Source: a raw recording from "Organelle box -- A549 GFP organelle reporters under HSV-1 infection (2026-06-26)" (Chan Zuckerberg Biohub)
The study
Live A549 human lung adenocarcinoma cells, each well carrying one GFP-tagged organelle marker, are left uninfected or given mCherry-tagged herpes simplex virus 1 (HSV-1) at MOI 3 and imaged on a spinning-disk confocal.

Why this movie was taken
It is one of 32 infected fields (wells B1, C1) for this marker, with 9 uninfected fields (well A1) for comparison; it was not chosen for its content. Top left: GFP-tagged NPM1, a nucleolus marker, as a maximum projection that may not span the whole cell depth. Top right: label-free phase, one plane, reconstructed from brightfield. Bottom left: the virus's mCherry, which fills infected cells, one plane. Bottom right: Hoechst (DNA), one plane. Seven frames, every 3 h from 0 to 18 h after virus was added; 0.352 µm per pixel. Cells can move, divide or detach unseen between frames. Contrast is fixed, gamma 0.7, and the brightest parts can saturate; bleaching, drift and focus are uncorrected. Fields of one well may overlap and are not independent replicates.

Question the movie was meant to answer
Do the NPM1 signal, DNA stain, cell shape and viral mCherry change over 18 h after virus is added, and if so, when and in which cells?

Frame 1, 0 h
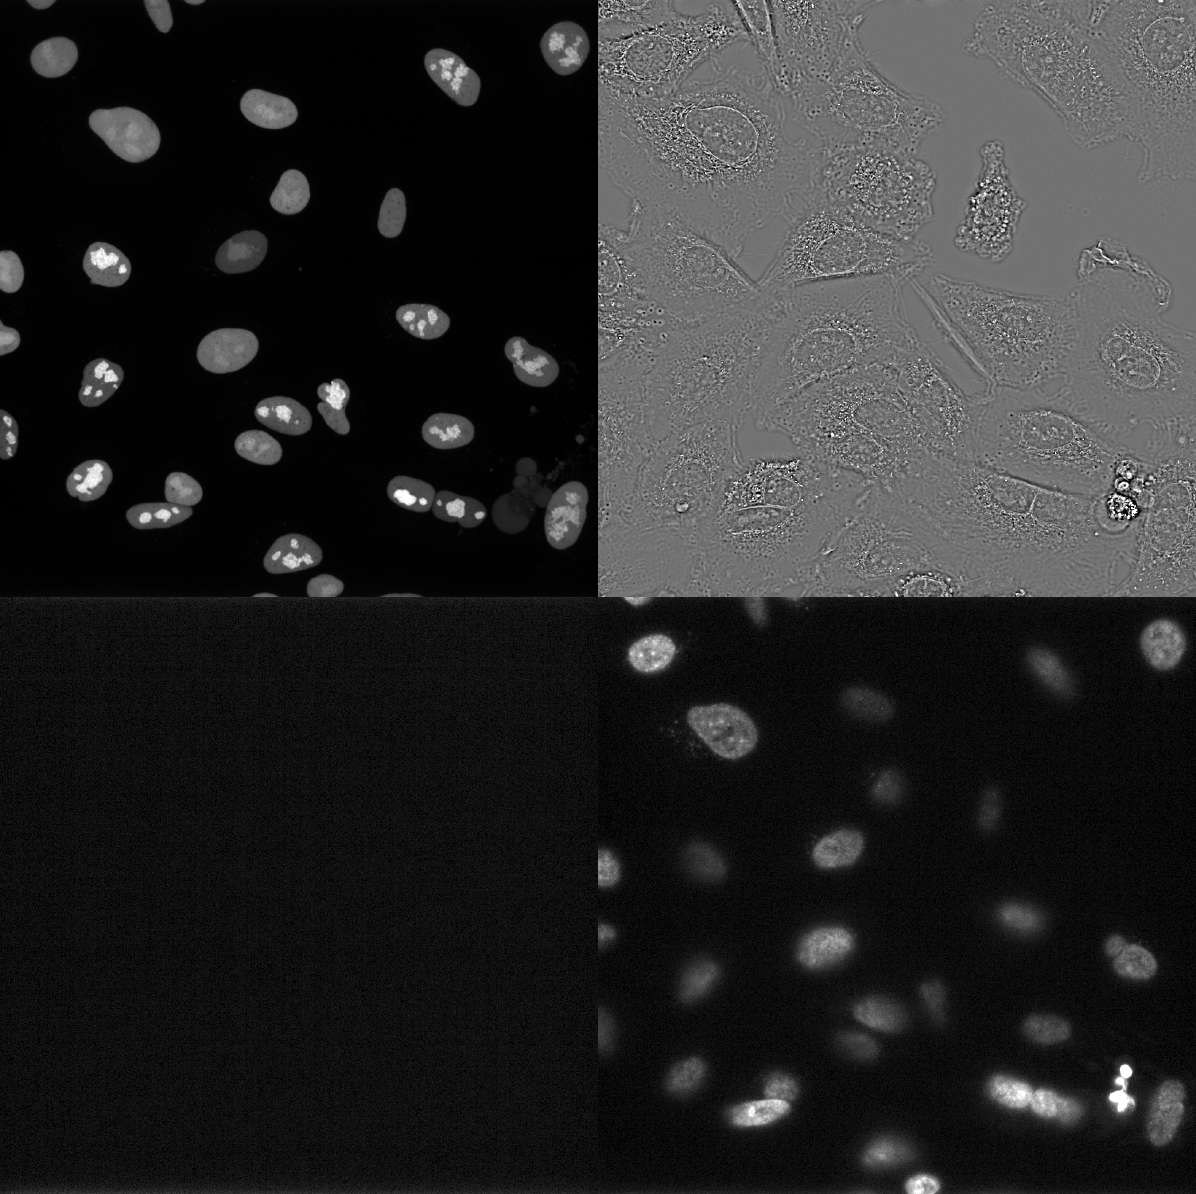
These A549 lung cancer cells assemble ribosomes in nucleoli, condensates built around active rRNA genes. NPM1 concentrates in the outer granular component, where it binds rRNA and assembling ribosomal subunits while exchanging with the nucleoplasm, so its distribution reports nucleolar organisation. HSV-1 will probe that organisation. In other work, the virus pushes host chromatin to the nuclear rim as its replication compartments grow [PMC6832731], and its UL24 protein is sufficient to relocalise NPM1 (B23) [PMC3019417].

Infection has not yet become detectable: no cell shows viral mCherry, as expected before a newly delivered genome could express it. Most cells are spread and adherent, with granular cytoplasm around oval nuclei, and Hoechst-stained chromatin fills those nuclei without obvious displacement to the rim.

The population is already mixed, though. Of 29 measurable nuclei, 19 hold NPM1 in clear, lobed nucleoli, while 10 have it largely through the nucleoplasm with only faint nucleolar enrichment. That is more than culture alone shows: in three uninfected fields at this time, 79 of 81 nuclei have clear nucleoli. Viral gene expression is unlikely to explain it so early; handling before the first image, differing reporter levels or a difference between wells could, so diffuse NPM1 in a single cell cannot by itself identify infection. One cell is already dying, its DNA condensed into intensely stained fragments among rounded bodies carrying weak GFP signal, probably apoptosis that began before infection could cause it.

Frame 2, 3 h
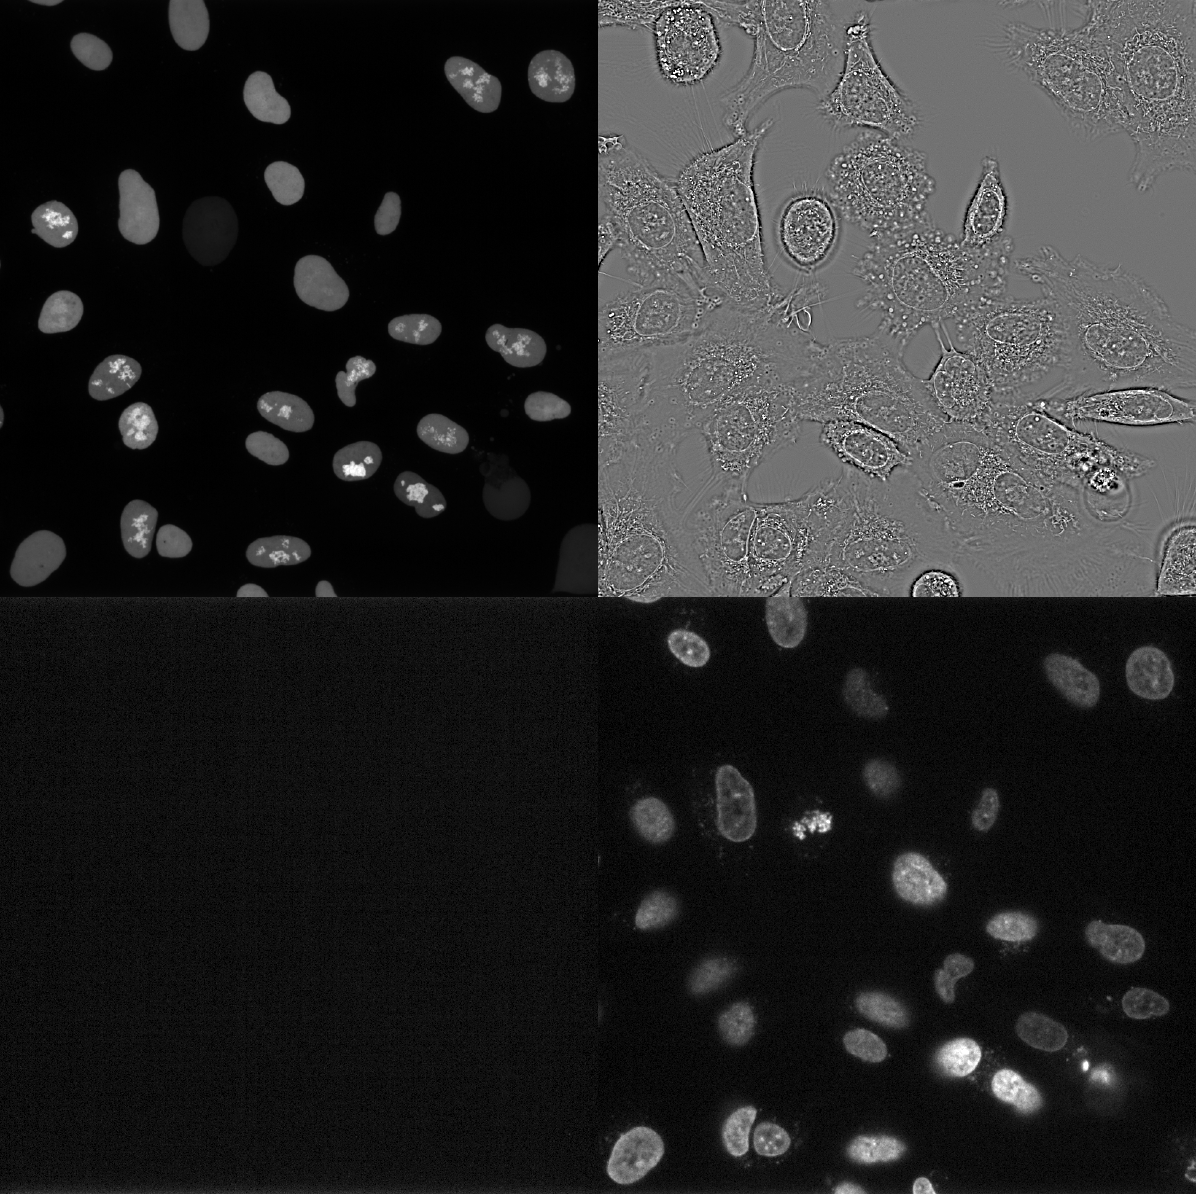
The nucleoli are reorganising before any viral mCherry is detectable. In many cells that had compact, lobed nucleoli, NPM1 now marks finer, lace-like or broken-up clusters that stand out less from the nucleoplasm, while several already diffuse nuclei have become almost uniform; only half the nuclei still have clear clusters. Bleaching could dim NPM1 but would not break up its pattern. Imaging or culture stress is an unlikely cause, because in three uninfected fields at this time 86 of 90 nuclei keep clear, compact nucleoli. The granular component is probably loosening as rRNA synthesis or ribosome assembly changes, driven by incoming virus or early viral proteins below the reporter's detection, although these fields cannot exclude an effect of the inoculum itself. The response is uneven: two neighbouring cells near the dying one keep dense nucleoli.

Two cells, one cut off by the lower right corner, have entered mitosis: they have rounded up, their chromatin is condensed into clumps, and NPM1 is spread faintly through the whole cell, as expected once nucleoli disassemble and the nuclear envelope opens. Elsewhere, some cells have narrowed or retracted, widening gaps in the layer, whereas uninfected cells are spreading to close theirs. Interphase chromatin still fills its nuclei without clear displacement to the rim.

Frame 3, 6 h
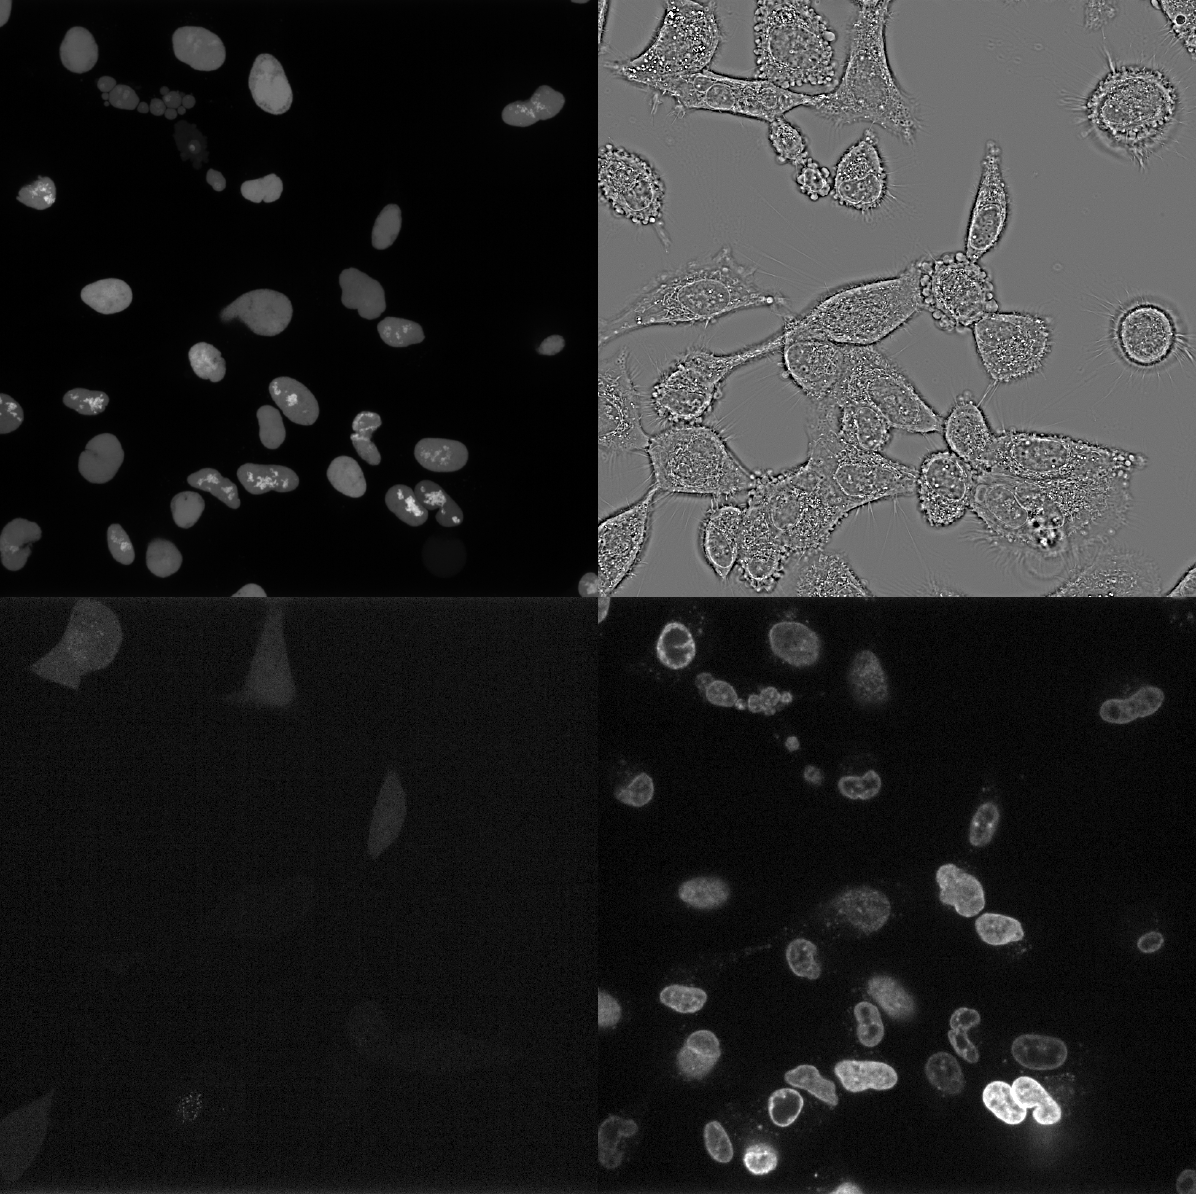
Viral gene expression has now become detectable, and the earliest cells are remodelling their nuclei. mCherry weakly fills four cells, with mostly diffuse NPM1, and is barely above background in two or three more. The elongated one already had diffuse NPM1 at 3 h, so that pattern was not a consequence of reporter expression. In the mCherry-positive cell near the upper left edge, DNA has moved to the nuclear rim while NPM1 still fills the interior. This fits replication compartments pushing chromatin outward. Another rim-stained nucleus contains fine mCherry puncta, whose identity this movie cannot settle.

Cell adhesion is failing more widely: many mCherry-negative cells have narrowed, blebbed or rounded, some leaving retraction fibres, and the layer has shrunk from about 73% of the field at 0 h to 54%. Culture or imaging stress is unlikely, because uninfected cells spread over the same period, from 61–70% to 81–91%. Infection still below detection is the likelier cause, with inoculum or signals from infected neighbours also possible. The two neighbours near the dying cell keep dense nucleoli, and lace-like clusters persist elsewhere, so nucleolar loosening has not become general dispersal.

One elongated cell now holds many small DNA bodies containing NPM1, perhaps micronuclei from a faulty mitosis, though its link to the earlier mitotic cell is uncertain.

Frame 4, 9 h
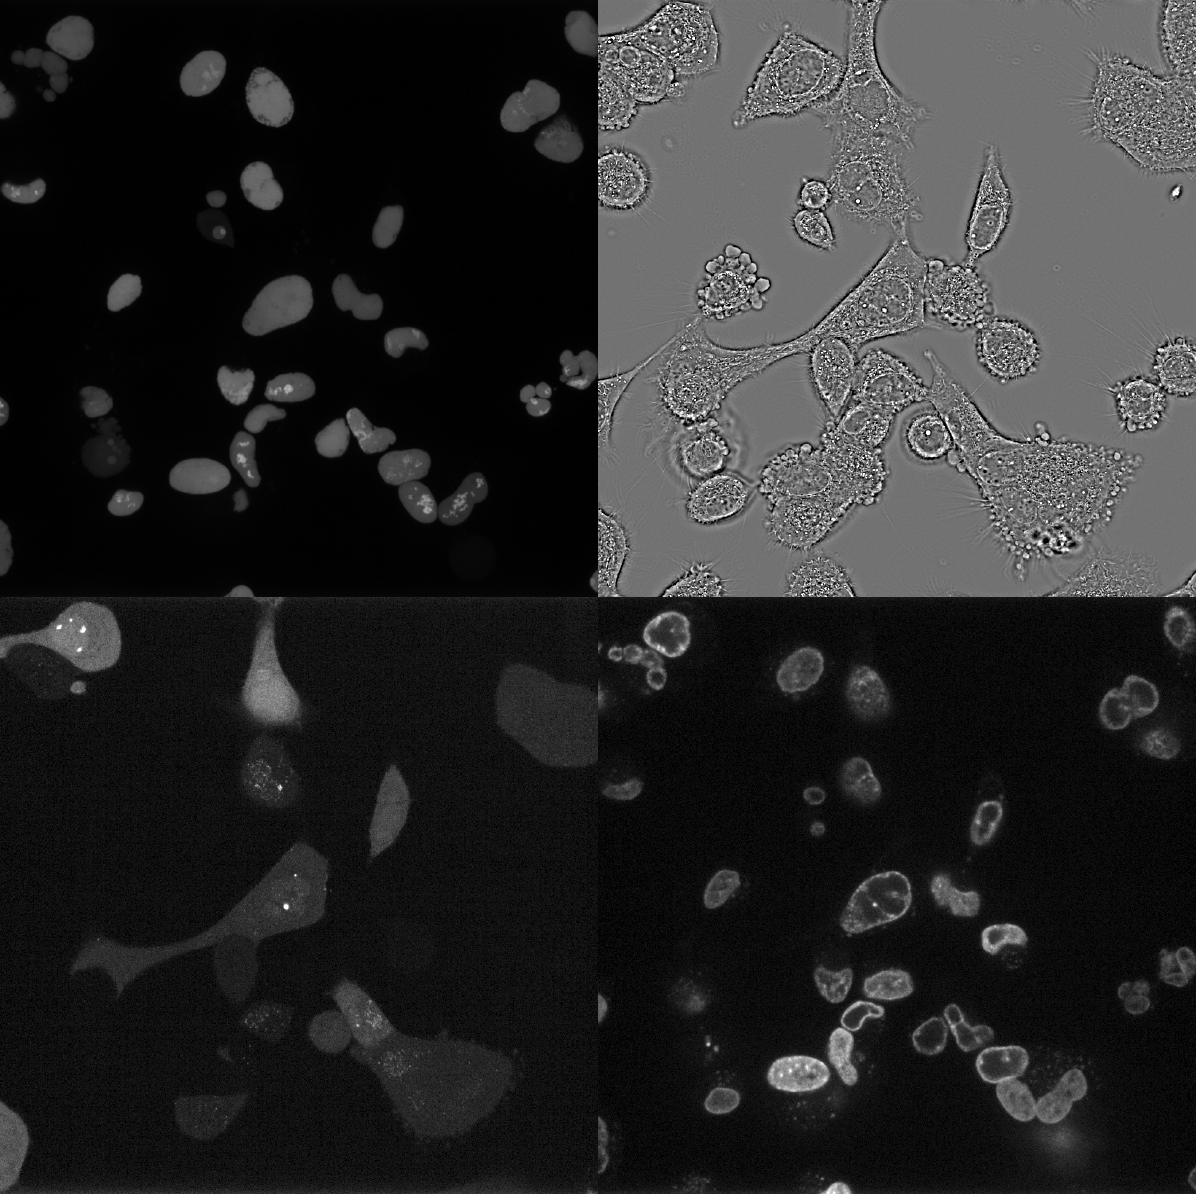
Viral gene expression has spread to roughly a dozen cells and strengthened in those that started first: mCherry is now much brighter in the cell at the upper left edge and the elongated cell at the top. Nuclear takeover is advancing with it. In the long central cell, newly mCherry-positive, the nucleus has enlarged and its DNA has moved from speckles throughout to a rim with thin strands, while NPM1 remains evenly spread. This fits growing replication compartments. Bright mCherry foci have formed in this nucleus and the upper left one without matching NPM1 foci, so they are probably viral assemblies or reporter aggregates, not nucleoli.

The two neighbours with dense nucleoli now hold smaller, dimmer NPM1 clusters and lie within a weakly mCherry-positive sheet, either overlapping or possibly fused cells. Nucleoli can therefore persist, loosened, into early expression.

Rounding has spread, including among mCherry-negative cells. At the right edge, two such cells contain multilobed nuclei with NPM1 clusters, perhaps products of faulty division.

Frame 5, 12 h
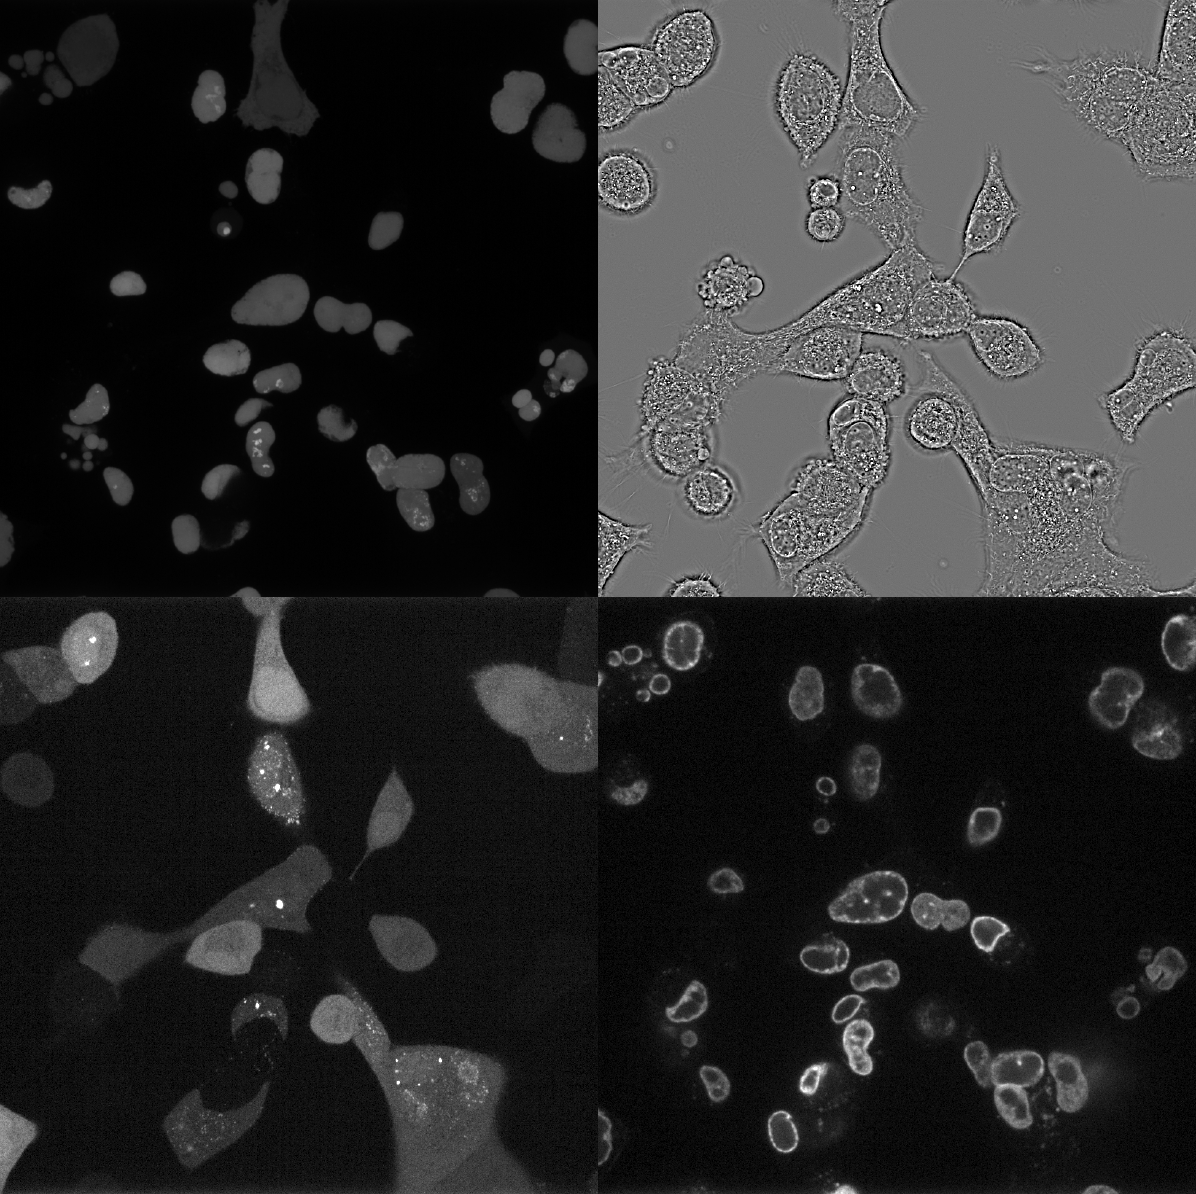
Two of the earliest, most strongly mCherry-expressing cells have now lost nuclear confinement of NPM1. In the elongated cell at the top and the upper left one, NPM1 has gone from filling the nucleus to spreading dimly through the whole cell. Neither is mitotic: Hoechst still outlines an oval nucleus, with DNA mostly at its rim. NPM1 has therefore probably leaked through a breached or abnormally permeable nuclear envelope, although altered transport could also redistribute it; HSV-1 is known to loosen the lamina. The long central nucleus, though similarly rim-stained, still retains NPM1, so chromatin displacement comes first there.

mCherry has brightened and spread to more cells. In the lower right sheet one nucleus is now uniform for NPM1, while its two once-dense neighbours keep only fine, dim clusters.

Near the left edge, a rounded cell with faint, cell-wide NPM1 at 9 h appears to have been replaced by small NPM1-filled bodies, perhaps micronuclei after a failed mitosis.

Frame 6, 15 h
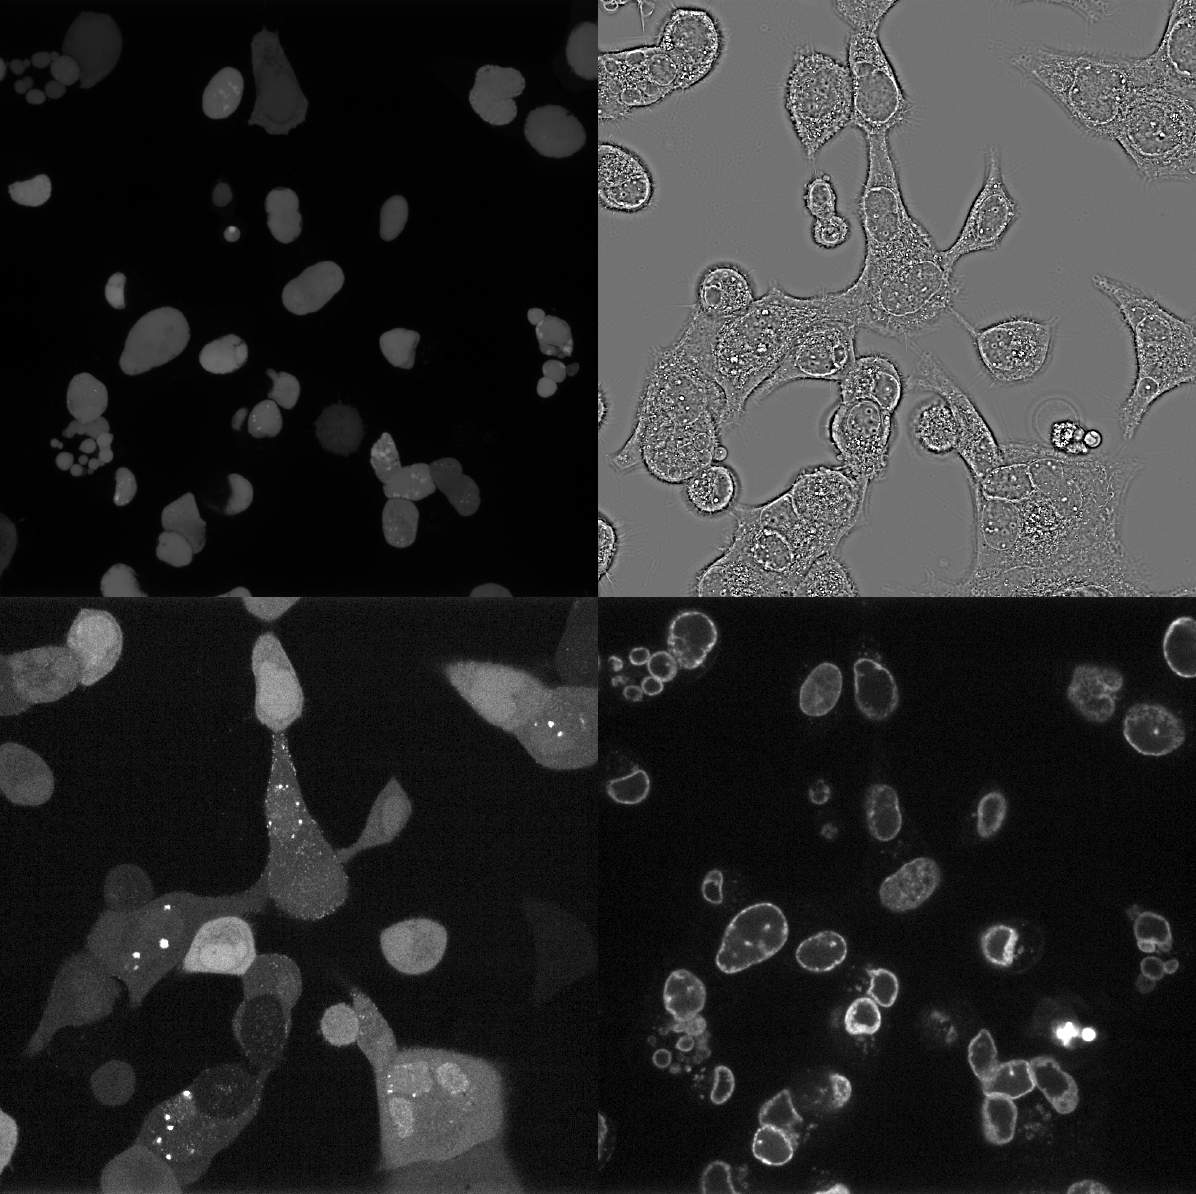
Nuclear takeover is now widespread, with mCherry detectable in almost every cell. In many cells, including the lower right sheet, chromatin has sharpened into a thin rim around a Hoechst-poor interior, as expected when replication compartments enlarge. Nucleolar NPM1 is dispersing alongside: a bean-shaped nucleus near the centre, clustered at 12 h, now appears almost uniform as weak mCherry fills its surroundings, and the sheet's two once-dense nuclei keep only specks. The change is not one-way, because the sheet nucleus that was uniform at 12 h has regained small clusters. In contrast, the mCherry-negative cell beside the elongated top cell keeps DNA throughout its nucleus and faint NPM1 clusters.

Within the sheet, mCherry now concentrates in several nuclei, suggesting nuclear import or retention. Two more strongly mCherry-positive cells, one rounded beside the sheet and one shrinking at the lower left edge, have become the third and fourth to spread NPM1 through their bodies; their disordered Hoechst staining leaves envelope failure or dying possible.

The punctate central cell now appears continuous with a formerly mCherry-negative neighbour whose DNA remains speckled. Fusion could have shared its mCherry, though overlap or new expression also fits. The intensely condensed DNA over the sheet is probably the original corpse returning to focus, not a new death.

